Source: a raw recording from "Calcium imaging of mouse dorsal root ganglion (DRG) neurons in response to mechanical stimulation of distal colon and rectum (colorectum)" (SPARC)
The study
The authors image whole mouse DRGs, ex vivo and still connected to the colorectum, to characterise how colorectal sensory neurons respond to mechanical and chemical stimuli and where they lie in thoracolumbar and lumbosacral ganglia.

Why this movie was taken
It is one of many routine recordings across ganglia, focal layers and stimuli, not chosen for what it shows. T13 DRG, male mouse 20200101, 13.5 weeks, saline group. VGLUT2 sensory neurons express GCaMP6f (brighter when calcium rises); widefield. The file name gives the stimulus as mucosal shear (fluid flow along the colorectal lining; 20-30 ml/min in the record); onset times are not recorded. Only a small share of a ganglion's neurons serve the colon. Top: fluorescence as deposited, reduced in size. Bottom: same field, aligned, showing each spot's rise over its baseline relative to its surroundings (black none, white 4%), lightly smoothed in space and time; it hides field-wide changes, and focus shifts, movement or debris can light it up. Rings or crescents during tissue shifts are probably dust. 180 frames, 0 to 29.8 s, one kept in 10, so brief events can be missed. Scale not recorded; the record's pixel size and frame rate don't fit this file.

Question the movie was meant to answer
Do any neurons in this ganglion change their calcium signal during the recording with mucosal shear, and if so where and when?

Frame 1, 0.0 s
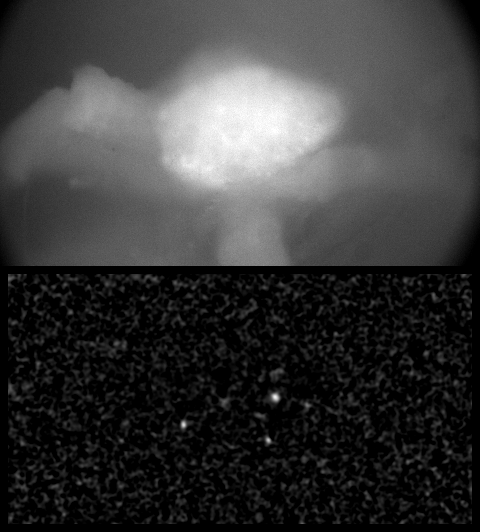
This is a thoracolumbar sensory ganglion, T13, packed with the cell bodies of neurons whose axons run to the periphery and to the spinal cord. A few of these neurons reach the colorectum. When fluid shears the mucosa, the force may open mechanically gated channels in their endings, directly or through signals from the epithelium. If spikes then reach the soma, voltage-gated calcium channels open, calcium binds GCaMP6f, and the cell brightens within a fraction of a second, then fades over a second or more as calcium is pumped out and buffered. The experiment asks which somata, if any, do this.

The VGLUT2 neurons fill the ganglion with strong resting GCaMP fluorescence, while the attached nerve or root tissue is much dimmer. Most of them sit at baseline, but three compact, roughly soma-sized spots are already raised: the strongest within the ganglion body, one near its margin on the side of the cut-off tissue stalk, and one toward its opposite end along that same margin. They are probably neurons with elevated calcium, either firing spontaneously or recovering from earlier activity. Because shear onset is unknown, a response already under way is possible too, and one frame cannot exclude slight movement of bright cells.

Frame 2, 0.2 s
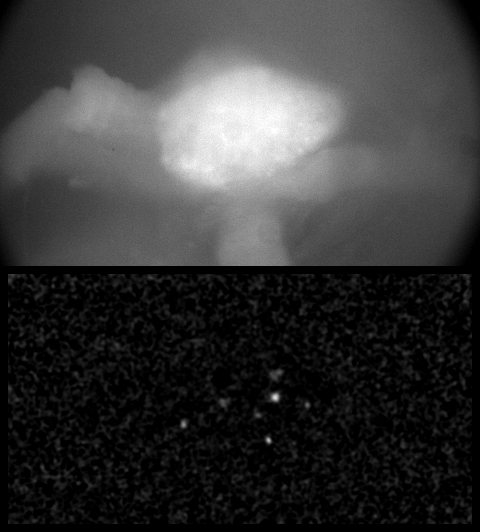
No new neuron has switched on. The same three somata are still raised 0.2 s later, each in the same place within the ganglion, so they are more likely cells with elevated calcium than random noise. Slight tissue movement is still not excluded. The strongest cell and the one on the stalk-side margin hold nearly steady, as expected if calcium is being cleared slowly or continued spiking is replacing what is pumped out.

The soma at the opposite end of that margin looks dimmer. That could be the start of recovery as calcium leaves and GCaMP6f releases it, but one step this short cannot separate decay from flicker.

A few weaker spots around the strongest cell, already faintly present at the start, stand out more now mainly because the background is quieter, so I would not call them newly recruited. The rest of the ganglion shows no local rise, and nothing yet ties these cells to shear.

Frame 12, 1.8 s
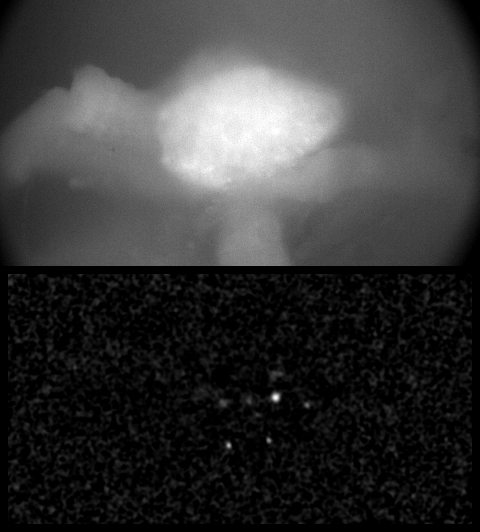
A fourth soma is entering a calcium rise while an earlier one returns to baseline, so activity is turning over cell by cell. The newcomer lies on the stalk-side margin, between the two marginal cells seen at the start. It emerges at about 1.3 s and peaks near 1.8 s, as expected if spikes are admitting calcium faster than the soma clears it. It sits at a bright edge, but the ganglion moves sideways far too little here to produce a rise of this size.

The soma at the opposite end of that margin has lost its signal within about a second, which supports the earlier guess of recovery. The other marginal cell peaks near 0.5–0.7 s, then declines, resembling a short burst followed by calcium clearance. The strongest cell climbs a little and holds, probably through continued firing. Such different time courses argue against one shared tissue shift. Without a known onset, they could reflect shear or spontaneous firing.

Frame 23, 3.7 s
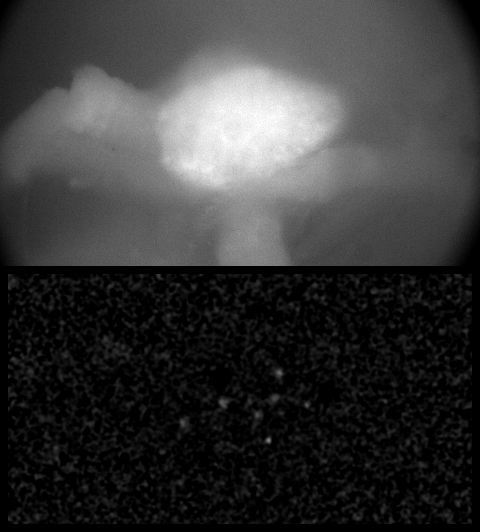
The most active neuron has probably stopped firing, or fires too slowly to hold its calcium up. Its signal eases from about 1.5–2 s and falls smoothly to about a quarter of its peak by 3.7 s, as pumps and buffers clear calcium and GCaMP6f releases it. The fourth soma, on the stalk-side margin, also fades and is almost gone by about 3.3 s, so its rise was a transient of roughly two seconds.

Other cells are rising. The first stalk-side marginal cell falls low around 2.7–3.0 s, then brightens again by 3.7 s, suggesting a second burst. A weak neighbour farther along the margin dips and recovers at about the same time, but the ganglion stays too still for movement to explain either. One neighbour of the strongest cell is modestly stronger by 3.7 s, and a faint signal returns in the soma at the margin's opposite end.

Another cell in the ganglion body, away from this cluster, behaves in the opposite way: its resting fluorescence sinks by about 4% over the first three seconds, then starts to recover. This staggered pattern resembles ongoing firing more than one common response to shear.

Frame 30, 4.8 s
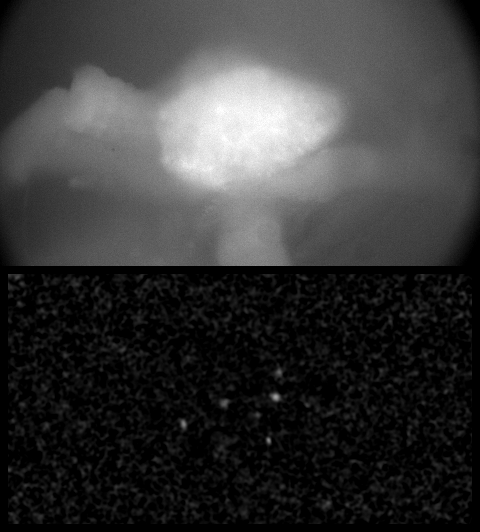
Calcium activity shifts again between neurons, without spreading through the ganglion. The body neuron that was strongest at the start fires again: its calcium, down to about a quarter of its first peak near 3.7 s, climbs from about 3.8 s and is the largest of the compact local rises by 4.8 s. That fits a second burst admitting calcium before the first load has fully cleared. The soma at the opposite end of the margin also strengthens from 3.7 s, peaks near 4.3–4.5 s and then eases, a renewed rise rather than flicker. The stalk-side marginal cell peaks around 4.0–4.3 s and declines, as after a second short burst, and a small spot farther along brightens and fades at nearly the same time.

A different body soma, on the side away from the stalk, brightens sharply in the deposited fluorescence between about 3.5 and 4.7 s, by at least 5%, and stays bright. It is probably a neuron that has started firing steadily, although a particle settling there is not excluded; the change display misses it, probably because the raised level became its baseline.

Shear could drive some of these rises, but their staggered timing still does not identify a common onset.

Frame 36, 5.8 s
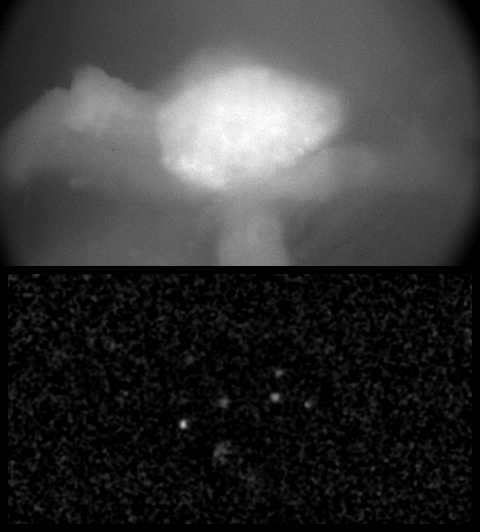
The lead passes again to another neuron. The soma at the opposite end of the stalk-side margin, after easing to about 5.3–5.5 s, climbs through 5.7 s to become the strongest at 5.8 s, probably because renewed firing admits calcium before the last load is cleared. The body neuron that led before holds until about 5.3 s, then declines, as if its burst has slowed or stopped. Two weaker body cells stay modestly raised.

The stalk-side marginal cell keeps sinking, to less than a third of its 4.2 s peak by about 5.7 s, while the small spot farther along stays weakly raised and fluctuates. The body soma that brightened at about 4 s keeps its new high fluorescence, which suggests that calcium entry there is being renewed.

A patch broader than the compact somata also builds from about 5.0 s at the ganglion's bright margin. It could be out-of-focus or grouped neurons, but slow edge drift is equally plausible. Nothing here reveals a common shear onset.

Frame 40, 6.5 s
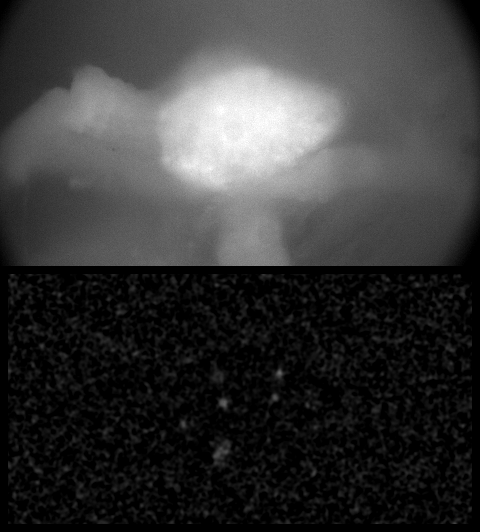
The soma at the opposite end of the stalk-side margin has probably ended its burst. It stays strong to 6.0 s, then falls steeply to a faint trace by 6.5–6.7 s, as expected when calcium entry stops and clearance takes over. This drop has a time constant of about 0.6 s, against about 2 s for the first decay of the strongest body cell. A smaller load in this soma, or a few leftover spikes in the body cell, could account for the difference. The former leading body neuron keeps declining, and the small spot farther along weakens.

Meanwhile, the two weaker body cells hold about level and are now among the clearest compact signals because the others have faded. A soft, faint spot appears at about 6.2 s in the ganglion body, on the soma whose fluorescence rose at about 4 s. That soma is therefore still at or slightly above its new high level, although its brightness is close to the recording's white limit and further gains would be hidden.

The broad marginal patch persists and remains ambiguous. Cells rising while others fall still points to independent activity rather than a shared shear onset.

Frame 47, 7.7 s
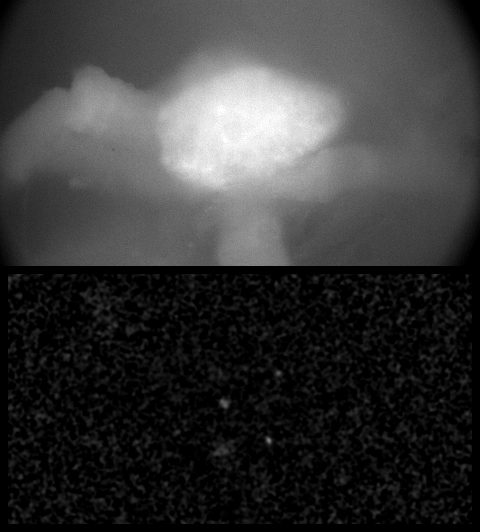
A soma on the stalk-side margin starts a new calcium rise: it is the marginal cell that already burst twice. It is faint at 6.8 s, climbs to about 7.3 s and is still bright at 7.7 s. A few tenths of a second to climb fits a short run of spikes admitting calcium. Its bursts recur every few seconds, which suits ongoing firing, and the ganglion moves too little for edge motion to mimic rises of this size.

One body neuron stays raised throughout, so its firing probably keeps pace with clearance. The other eases slightly, and the former leading cell is close to baseline by about 7.7 s. The soma at the margin's opposite end is down to a trace from 6.7 s, completing most of its recovery. The soft body spot lasts to about 7.3 s over a soma that stays bright in the deposited fluorescence, which favours a steadily active neuron over noise.

The broad marginal patch weakens. A diffuse haze outside the ganglion after 7.3 s is probably drift or scattered light. No shared shear onset appears.

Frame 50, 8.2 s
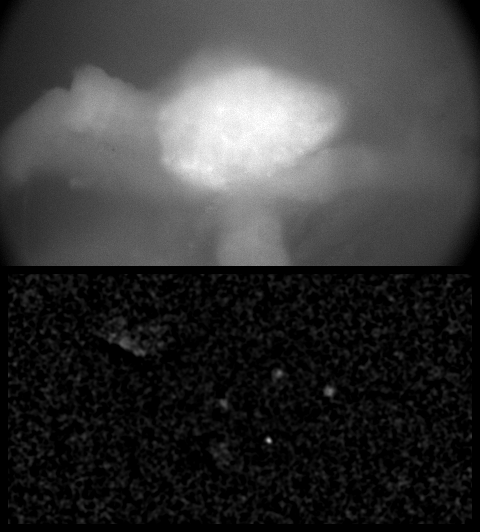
A soma near the ganglion's tapered end, away from the attached nerve tissue, starts a calcium rise. It is at or near baseline until about 7.8 s, appears by 8.0 s and is clearly raised at 8.2 s. A rise over a few tenths of a second in a compact, round spot fits a short burst of spikes opening calcium channels in one neuron.

The stalk-side marginal cell also climbs further and is now the brightest, so its firing probably still outpaces clearance. One body neuron strengthens modestly, while the stronger of the two at 7.7 s fades, as if its firing has slowed. Three cells rising together could hint at a shared drive such as shear, but their starts differ and the onset is unknown.

The haze outside the ganglion has become a patch with a sharp border along the attached tissue's edge, and its position shifts. That makes tissue movement or drifting material likelier than scattered light, and I would not count it as neuronal. The compact rises sit well away from it.

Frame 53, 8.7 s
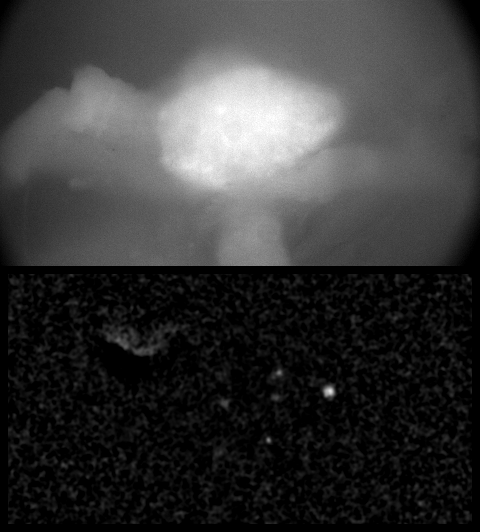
The neuron near the ganglion's tapered end keeps firing, probably, and now carries the largest calcium rise. Its signal climbs steadily from 8.2 to 8.7 s with no plateau, so the whole rise has lasted about a second. That suggests a train of spikes, each admitting calcium before the last load is cleared, rather than one brief burst. The rise fills a single soma-sized spot that stays in place, and its neighbours do not brighten with it, which argues against tissue movement.

The stalk-side marginal cell declines by about 8.5 s and then eases more slowly, as if its firing has slowed. The body neurons raised at 8.2 s stay level or weaken slightly. From 8.5 s the body neuron that was strongest in the first seconds returns at about a quarter of its first height, in the same place, so it probably fires a few more spikes. A stimulus could be driving the tapered-end cell, but no wider group joins it.

The patch along the attached tissue has become a crescent beside a darkened area, which strengthens the case for movement or debris there.

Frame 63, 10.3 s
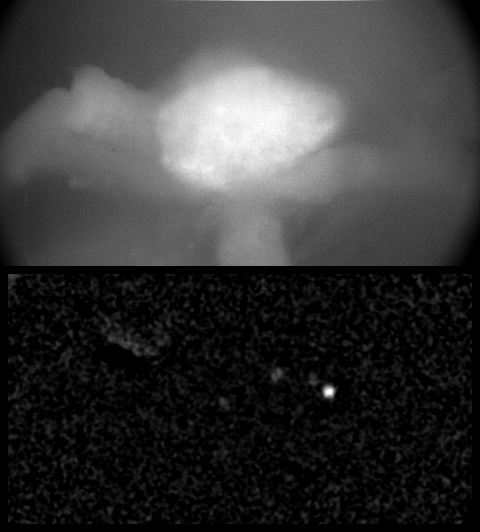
The neuron near the tapered end is probably still firing, because its calcium stays high more than two seconds after the rise began. Its signal strengthens between 8.7 and about 9.5 s and then holds near the top of the display range; the deposited fluorescence, which is not saturated there, also levels off at about 5% above its surroundings. With no decay, calcium entry must be matching or exceeding clearance. This is now the largest local rise in the movie, confined to one soma that stays in place. That makes it the best candidate so far for a sustained response to shear, although spontaneous firing remains possible without an onset time.

From about 9.5 s a faint, separate spot persists on its body-facing side, perhaps a weakly active or deeper neighbour. Meanwhile, the stalk-side marginal cell fades to near baseline by about 10 s, ending its third burst. Two body neurons stay weakly raised, while the first strongest cell ends its small third rise by about 10 s. There is still no general recruitment.

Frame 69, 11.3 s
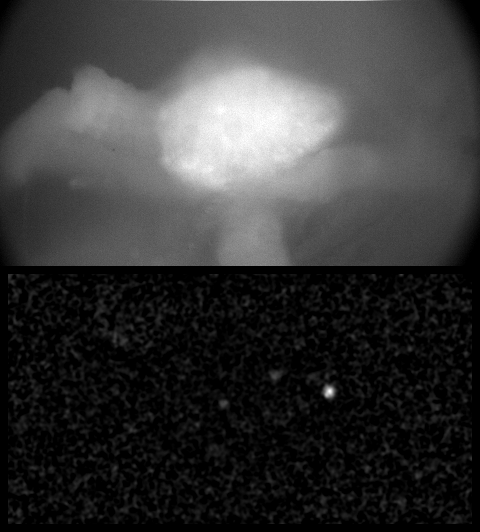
The neuron near the tapered end is starting to lose calcium, probably because its firing has slowed and clearance now slightly outpaces entry. Its signal holds near the top of the display range to about 10.7 s, then eases, leaving a smaller bright core at 11.3 s. It is still by far the most raised soma, more than three seconds after its rise began. Either some spikes continue or a large load is draining slowly through pumps and buffers; a slight focus change could add to the dimming.

The weak signal on its body-facing side stretches into a faint streak, then is nearly lost by 11.3 s. That makes a distinct active neighbour less certain; scattered light or a process is possible. Of the two weakly raised body neurons, the one nearer the tapered end eases slightly, while the other becomes a little clearer.

The crescent by the attached tissue fades almost completely without a matching collapse in the tapered-end cell, supporting separate causes. No new neuron joins, so nothing suggests a recruited group.

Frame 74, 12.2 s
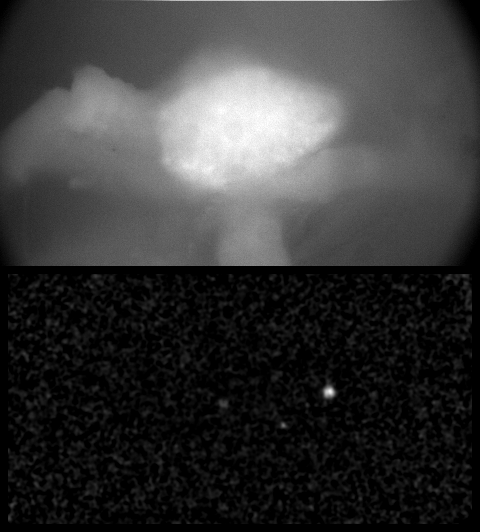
The neuron near the tapered end is still holding a large calcium load about four seconds after its rise began, so some firing probably continues. Its signal eases from about 11 s, steadies near 12.0 s and fills the same soma-sized area at 12.2 s, so calcium entry is still roughly keeping up with clearance, although a small focus change could produce so shallow a change.

A small spot in the ganglion near the stalk-side margin, toward the tapered end, is diffuse at 11.5–11.7 s and becomes more compact by 12.0–12.2 s. It lies between the marginal cell that burst three times and the small spot that flickered early on, and matches neither, so it is a new site: probably a neuron firing its first few spikes of the recording. Meanwhile, the body neuron nearer the tapered end falls to a trace by 12.0 s, and the other stays faintly raised. The last of the disturbance along the attached tissue has gone while the tapered-end cell persists, so movement there does not explain its signal.

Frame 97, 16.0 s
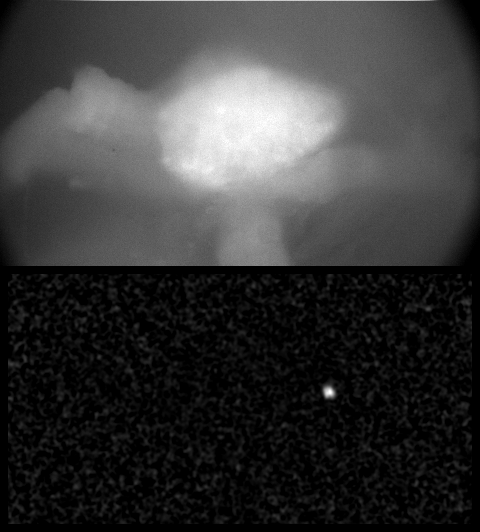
The neuron near the tapered end is probably still firing, holding a high calcium load about eight seconds after its rise began. In mouse DRG somata, GCaMP6f usually returns to baseline within 1–2 s (PMC6513768), so calcium entry is probably being renewed. A slowly adapting response to continued shear would look like this, but so would sustained spontaneous firing.

Its signal dips by about a third at 12.7 s, recovers by 13.5 s and stays high to 16.0 s. The small marginal spot peaks near 12.8 s, then decays over about two seconds and is near baseline by about 15.5–16 s, as after a burst. The dip and the peak coincide, and a faint patch also appears on the tapered-end cell's body-facing side. The ganglion does not shift sideways at this moment, though, and the small spot had been climbing for more than a second and outlasts the dip. It is therefore probably a real neuron, and the tapered-end cell probably just paused; a slight local focus change could still deepen the dip.

The last weakly raised body neuron also fades, to baseline by about 16 s. One soma now stands alone among the local rises, and the earlier turnover has quietened.

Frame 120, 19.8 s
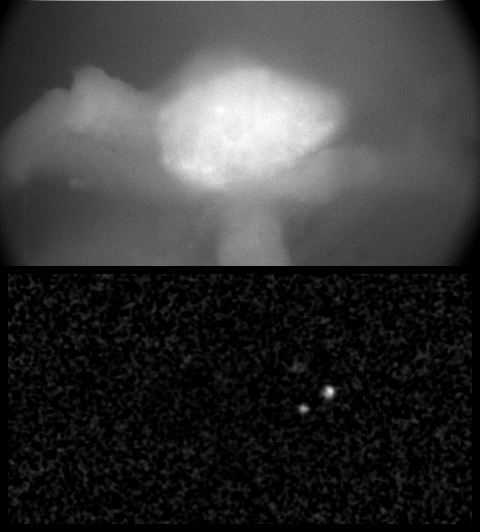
A second neuron probably begins firing near the ganglion's tapered end, on the stalk-side margin. Its calcium signal is absent or barely detectable at 16.6 s, clear by 17.3 s and then builds to its highest level at about 19.8 s. A climb of more than two seconds suggests repeated spikes whose calcium adds up, rather than one short burst. This is a new site: it lies well away from the small neuron that peaked at 12.8 s, and it sits beside, not on, the small spot that flickered in the first six seconds. It strengthens while the tapered-end cell stays high through about 19.1 s, as expected of a separate neuron.

The tapered-end cell is still strongly raised about 12 seconds after its rise began, which supports renewed calcium entry over slow clearance of one load. It dims slightly by 19.8 s, as a diffuse patch appears in the neighbouring ganglion body, so a small focus shift may contribute at the end. Two nearby cells active together could share a shear drive, but their starts differ by about nine seconds, and most of the ganglion stays quiet.

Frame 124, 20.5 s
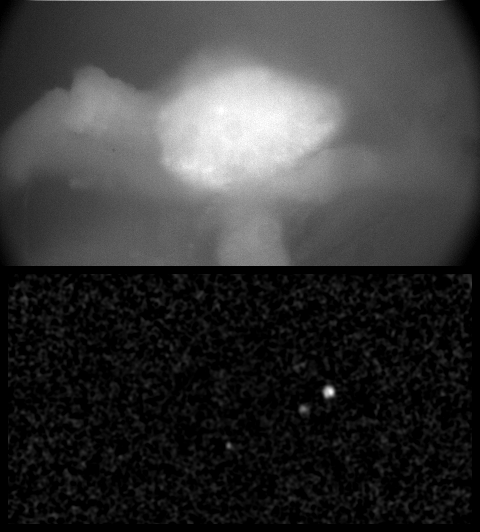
The second neuron has probably slowed its firing, while the tapered-end neuron holds a steady, high calcium level more than 12 seconds after its rise began. The second cell's signal falls from 19.8 to 20.5 s but remains above baseline, as expected if clearance now outpaces calcium entry.

The diffuse patch in the neighbouring ganglion body fades over the same interval, so a small focus shift reversing could contribute, but the second cell's slow build-up beside a steady neighbour favours a real neuron.

A marginal soma near the stalk also fires again. A compact spot appears at about 20.2 s and is strong at 20.5 s, exactly where the fourth soma brightened near 1.8 s and at about two-thirds of that height. A rise within a few tenths of a second in the same place fits a second short burst in that neuron. It starts as the second tapered-end cell is already declining, so the two do not share an onset.

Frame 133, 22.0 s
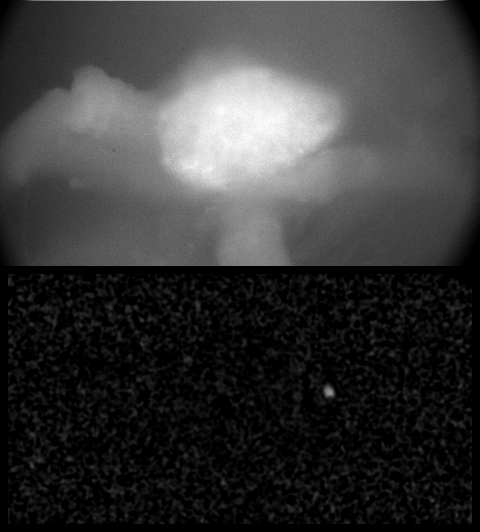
The neuron near the tapered end is probably slowing or stopping its firing about 14 seconds after its rise began. Its calcium signal stays high to about 20.9 s, then falls steadily to about two-thirds by 22.0 s and shows no sign of the quick recovery that followed its earlier dip. So gradual a fall fits clearance outpacing entry, but a few residual spikes could still be slowing the decay.

The second neuron finishes most of its recovery, reaching baseline by about 22 s. The two cells now fall together, with the second leading. If shear drove them, this could be adaptation or the end of flow, though unrelated bursts could also end close together.

A faint streak on the tapered-end cell's body-facing side returns at 21.3–21.6 s, then fades. It resembles the one near 11 s and may be the cell's process or slight movement. The marginal soma near the stalk fades in steps and is nearly back to baseline by 22 s, so its second transient lasted about two seconds, much like its first.

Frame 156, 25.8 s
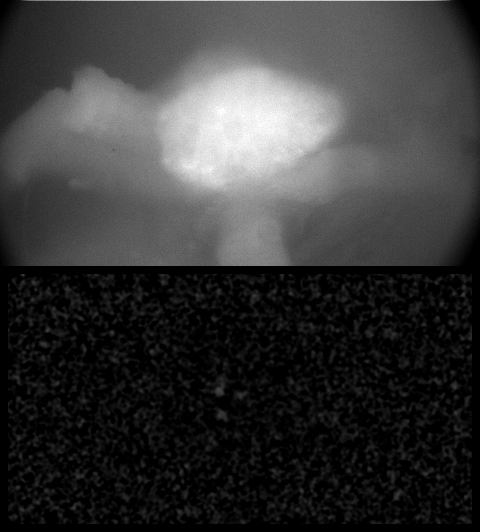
The neuron near the tapered end has probably stopped firing, and its soma is clearing its calcium load. The signal shrinks through 22.6 and 23.3 s, is still about a quarter of its plateau at 24.5 s and only a trace by about 25.5 s. The fall has a time constant of about 3 s, slow for a DRG soma, where GCaMP6f usually returns to baseline within 1–2 s (PMC6513768). So spikes probably thinned out before stopping, or a large load drained slowly. The whole episode lasted about 17 seconds in this one cell. It could be a slowly adapting shear response that ended, or a long spontaneous discharge.

As it goes quiet, weak signals return in the middle of the ganglion body. A faint spot that comes and goes between 22.6 and 24.0 s lies on the soma that has stayed bright since about 4 s. A clearer one appears by 25.1 s, joined by one or two neighbours at 25.5–25.8 s. They lie on either side of the body cell that was weakly raised until about 16 s, not on it, so they are probably other neurons beginning to fire. They are faint and close together, so a slight focus shift remains possible.

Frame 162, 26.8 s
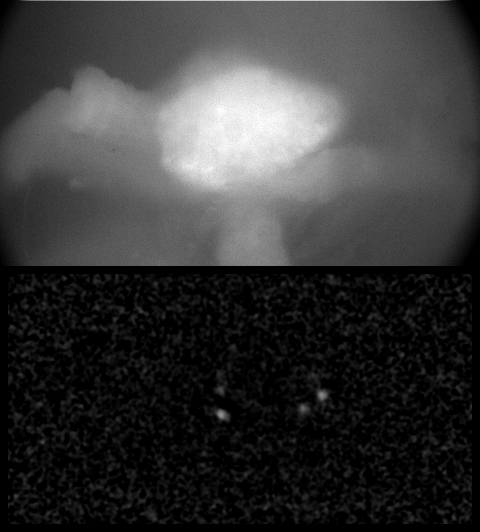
Three neurons begin or steepen calcium rises almost together. Two lie near the ganglion's tapered end. One is the marginal neuron that fired from about 17 to 21 s, rising again from about 26.3 s in the same place. The other emerges at about 26.1–26.3 s and climbs through 26.8 s; it sits about one soma width from the centre of the long-firing cell, so it is probably an adjacent neuron, not that cell restarting. Rises over a few tenths of a second in compact, separate spots fit short spike trains in individual somata.

In the ganglion body, the soma nearer the stalk, faint since about 25.5 s, also climbs steeply from 26.3 s, which supports a real neuron there. One neighbour stays weakly raised and another fades by about 26.5 s.

Three climbs within about half a second, two of them at the tapered end and one well away in the ganglion body, are the closest to a shared onset so far. A common shear drive could do this, but so could coincident spontaneous firing. The ganglion does not jump sideways at this time, and the fading neighbour argues against a uniform focus change.

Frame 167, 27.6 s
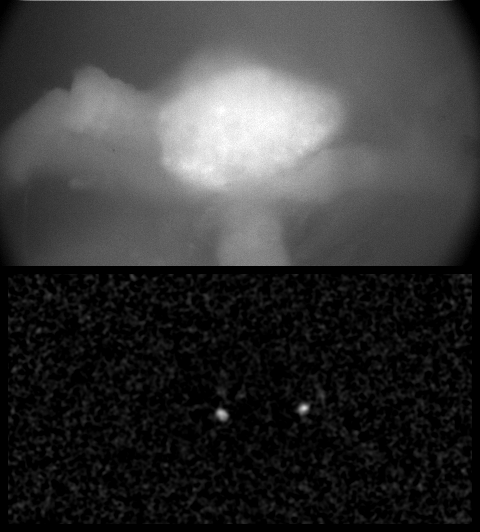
The two neurons near the ganglion's tapered end now part ways: the marginal one probably keeps firing, while the soma beside the silent long-firing cell stops after only a brief burst. The marginal cell's signal climbs steadily from 26.8 to about 27.5 s and stays high at 27.6 s, its strongest rise so far, as expected if successive spikes admit calcium faster than it is cleared. The neighbour peaks at about 26.9 s and has fallen to about half by 27.6 s. That decay, with a time constant of about 1.2 s, fits clearance after one short spike train.

The body soma nearer the stalk keeps climbing to a peak near 27.5 s, so it too is probably still firing, while its weak neighbour fades to a low level. The ganglion's position is steady across these changes, so sideways movement does not explain why one cell falls as the others rise. The near-common onset at 26.3–26.5 s therefore leads to three different time courses. Cells with different adaptation could do this under one shear drive, but it is no evidence for one.

